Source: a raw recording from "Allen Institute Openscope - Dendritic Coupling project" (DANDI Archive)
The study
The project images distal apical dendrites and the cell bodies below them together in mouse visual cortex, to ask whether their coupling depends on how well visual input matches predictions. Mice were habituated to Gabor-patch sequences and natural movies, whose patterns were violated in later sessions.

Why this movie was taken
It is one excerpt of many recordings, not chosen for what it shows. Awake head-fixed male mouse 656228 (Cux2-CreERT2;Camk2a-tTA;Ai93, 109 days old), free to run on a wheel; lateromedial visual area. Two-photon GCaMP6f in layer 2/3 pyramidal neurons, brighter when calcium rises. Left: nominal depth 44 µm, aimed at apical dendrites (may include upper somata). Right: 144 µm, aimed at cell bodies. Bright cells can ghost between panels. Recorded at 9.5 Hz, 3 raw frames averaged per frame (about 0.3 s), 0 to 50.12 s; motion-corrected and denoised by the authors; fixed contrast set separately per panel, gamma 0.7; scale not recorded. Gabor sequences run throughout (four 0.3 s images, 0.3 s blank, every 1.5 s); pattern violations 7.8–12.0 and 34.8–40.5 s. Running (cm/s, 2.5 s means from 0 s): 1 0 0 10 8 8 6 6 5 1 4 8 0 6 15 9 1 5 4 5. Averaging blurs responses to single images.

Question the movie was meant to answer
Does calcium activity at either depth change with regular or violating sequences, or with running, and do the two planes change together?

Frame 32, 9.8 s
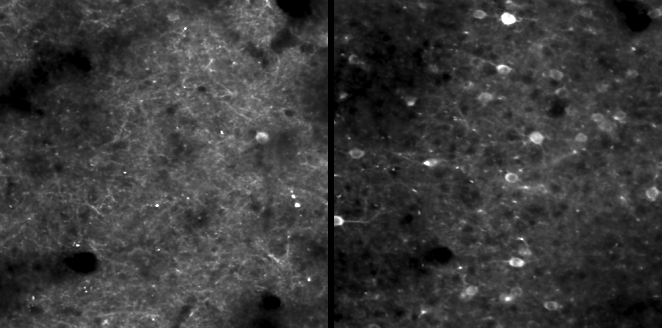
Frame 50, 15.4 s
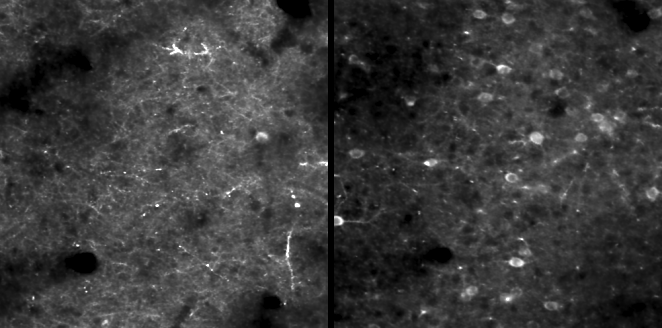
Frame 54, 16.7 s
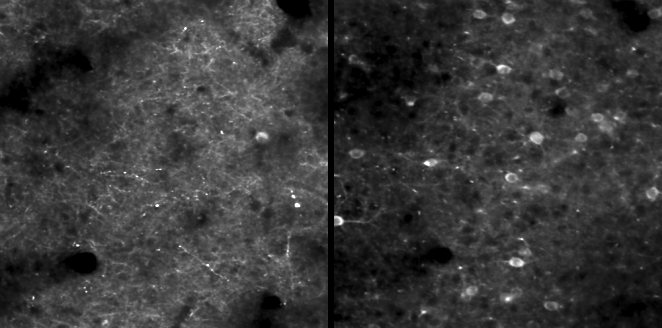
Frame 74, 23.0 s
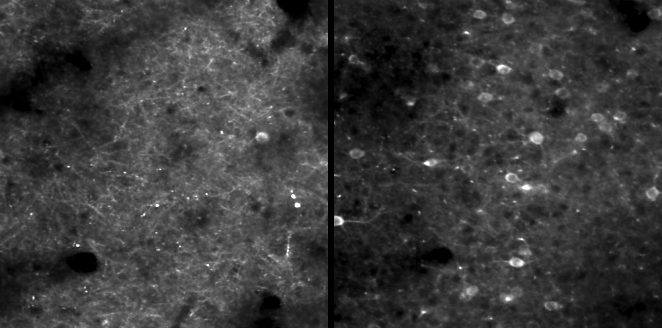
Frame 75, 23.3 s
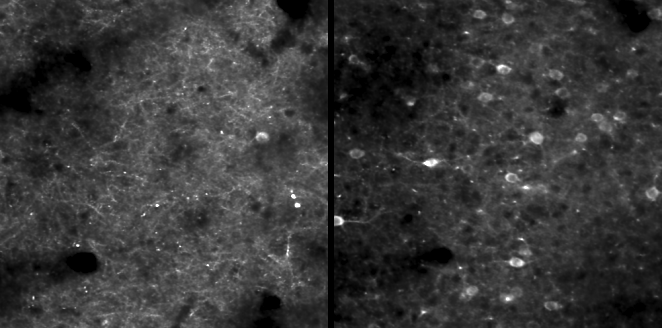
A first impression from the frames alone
A sequence-locked compact structure fires in runs and then falls silent. It fires 13 times, always within about 0.4 s of a sequence start. These include every sequence from 33.4 to 41.0 s, then none to the end although the sequences continue. The run starts before the second violation block and outlasts it, and spans a wide range of running speeds. This looks like switching responsiveness to a repeated stimulus, perhaps a slow excitability, attention or eye-position state, rather than surprise. It could be a dendrite or a small or partly sectioned cell.

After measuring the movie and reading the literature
Cell fires at pattern start, but not every time
In one 50-second clip a nerve cell in a mouse visual area fired 13 times, each time close to the start of a 1.5-second picture sequence but on only 13 of 34 starts; the suspected on/off switching is weak and was not seen in a clip of what is probably the same cell a week earlier, where the timing was also looser.

What failed comes first. The claim needs hit order that is not random and that repeats. Here the order is marginal: a hit follows a hit with probability 0.54 and a miss with 0.30 (p = 0.08), runs test p = 0.10, longest run of six p = 0.026 but noticed after the fact, lag-1 amplitude p = 0.04. A week earlier there is no clustering (longest run 2, p = 0.94). The 'silence' ends with a rise at the 49.8 s sequence, cut off by the clip end. Tests against orientation, pupil, gaze and the full session could not be run; the data are not in the record.

What holds: at (622,199) 13 of 13 clear events start near a sequence start, on 13 of 34 starts. R is 0.92, the best period 1.50 s, and none of 20,000 random-frame trains exceeded 0.78. Two of 16 active ROIs in this clip are locked, at different phases; 0 of 67 in the other mouse.

The same field was imaged seven days earlier, at a nominal depth 6 um deeper. A ring-shaped soma lies at the registered position, so I infer a sectioned soma. It is locked too, but less cleanly: R 0.77, and in 5 of 11 events the rise begins 0.48-0.68 s before a start. That speaks against a simple first-image response on that day. Which image drives the cell is untested.

Against my reading of private, independent variability: 51 of 175 ROIs covary with the hits at nominal p < 0.05, in both directions, six after Bonferroni, and a soma at (508,20) has rho 0.46. A shared state or shared tuning is open, and autocorrelation may inflate these counts. Plane means and the other locked cell do not follow. Running correlates here (p = 0.04) but not earlier; surprise does not (pooled p = 0.20).

Could processing have made it? Averaging three frames limits timing to about 0.3 s and can put an onset one frame before the stimulus, but has no 1.5 s period. The authors' denoising could smear events and was not testable without raw data. Display clipping touches at most 22% of the core in 12 frames and affects amplitude, not timing. Image shift is at most 0.05 px. The 50 s excerpt could have produced the apparent run and silence.

'A repeated stimulus' is itself uncertain: the predecessor design randomises orientation for each sequence. The nearest opened paper, PMC10192216, describes onset responses to these sequences; what is left is one more example. I commit to an ordinary sequence-start neuron with variable hits (0.75). A slow gating state stays at about 0.06.

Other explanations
1. Orientation tuning with random sequence order, as a main cause of hit/miss (0.4; compatible with the best explanation). For: in the predecessor design each sequence draws a mean orientation from four and resamples patches; a model responding to two of four orientations with 0.8 reliability gives a run of six or more in 7% of clips. Missing test: orientations are not in the record, nor is the meaning of 'fixed'.
2. Slow state: excitability, attention or gaze (0.2). For: p = 0.026 and 0.04 for order; running rho 0.36; 51 of 175 ROIs covary with the hits at nominal p < 0.05 (19 positive, 32 negative; 6 pass Bonferroni), and soma (508,20) covaries (rho 0.46, p = 0.006). These p-values ignore autocorrelation, and shared tuning could do the same. Against: no clustering at 102 d; plane means do not follow (rho -0.15, -0.13); the other locked cell has rho -0.11. Missing test: pupil and gaze.
3. Surprise (0.05). Against: pooled p = 0.20; hits on regular sequences.
4. Motion, focus or crosstalk (<0.02): a check.
5. Isolated dendrite (0.1). Against: ring soma at 102 d; the adjacent line-shaped process is not co-active.
6. Anticipation or response to late images (0.1). For: early rises at 102 d. Against: 13 of 13 start-aligned here.

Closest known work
Nearest: PMC10192216 (passages opened). Same: 1.5 s Gabor sequences, ROIs responding to stimulus onset, single-sequence traces by caption. Differs: other mice; no hit-order analysis in the passages read. Left as new: one LM cell's 34-sequence hit list, with looser locking a week earlier; no new principle.
PMC10860604 (passages opened): V1, L2/3 and L5, Gabor violations over days; averages and selectivity, not hit order.
PMC8397750 (passages opened): V1 L2/3 responses precise in time, variable in gain, largely stochastic across trials within a session; natural movies.
PMC9481246 (passages opened): behavioural state contributes to changes between repeats; population measure.
PMC4534383, PMC6037755, PMC509408 (abstracts only): shared gain, attentional fluctuations, and threshold amplification of variability.

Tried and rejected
Surprise preference (pooled p = 0.20). Running as the switch (p = 0.04 here, 0.30 earlier). Whole-plane state (no correlation with either mean), although individual ROIs covary, positively and negatively, so a shared state is not rejected. Motion and ghosting. Three shallow-panel spots near (309,279), (275,258) and (322,316) co-fire on 7, 4 and 6 of the 13 hits (rho 0.46-0.60): tuft branches of this cell or similarly tuned neurites; chosen after the fact, no traced connection, not pursued. The 97 d events were not attributed to this cell.

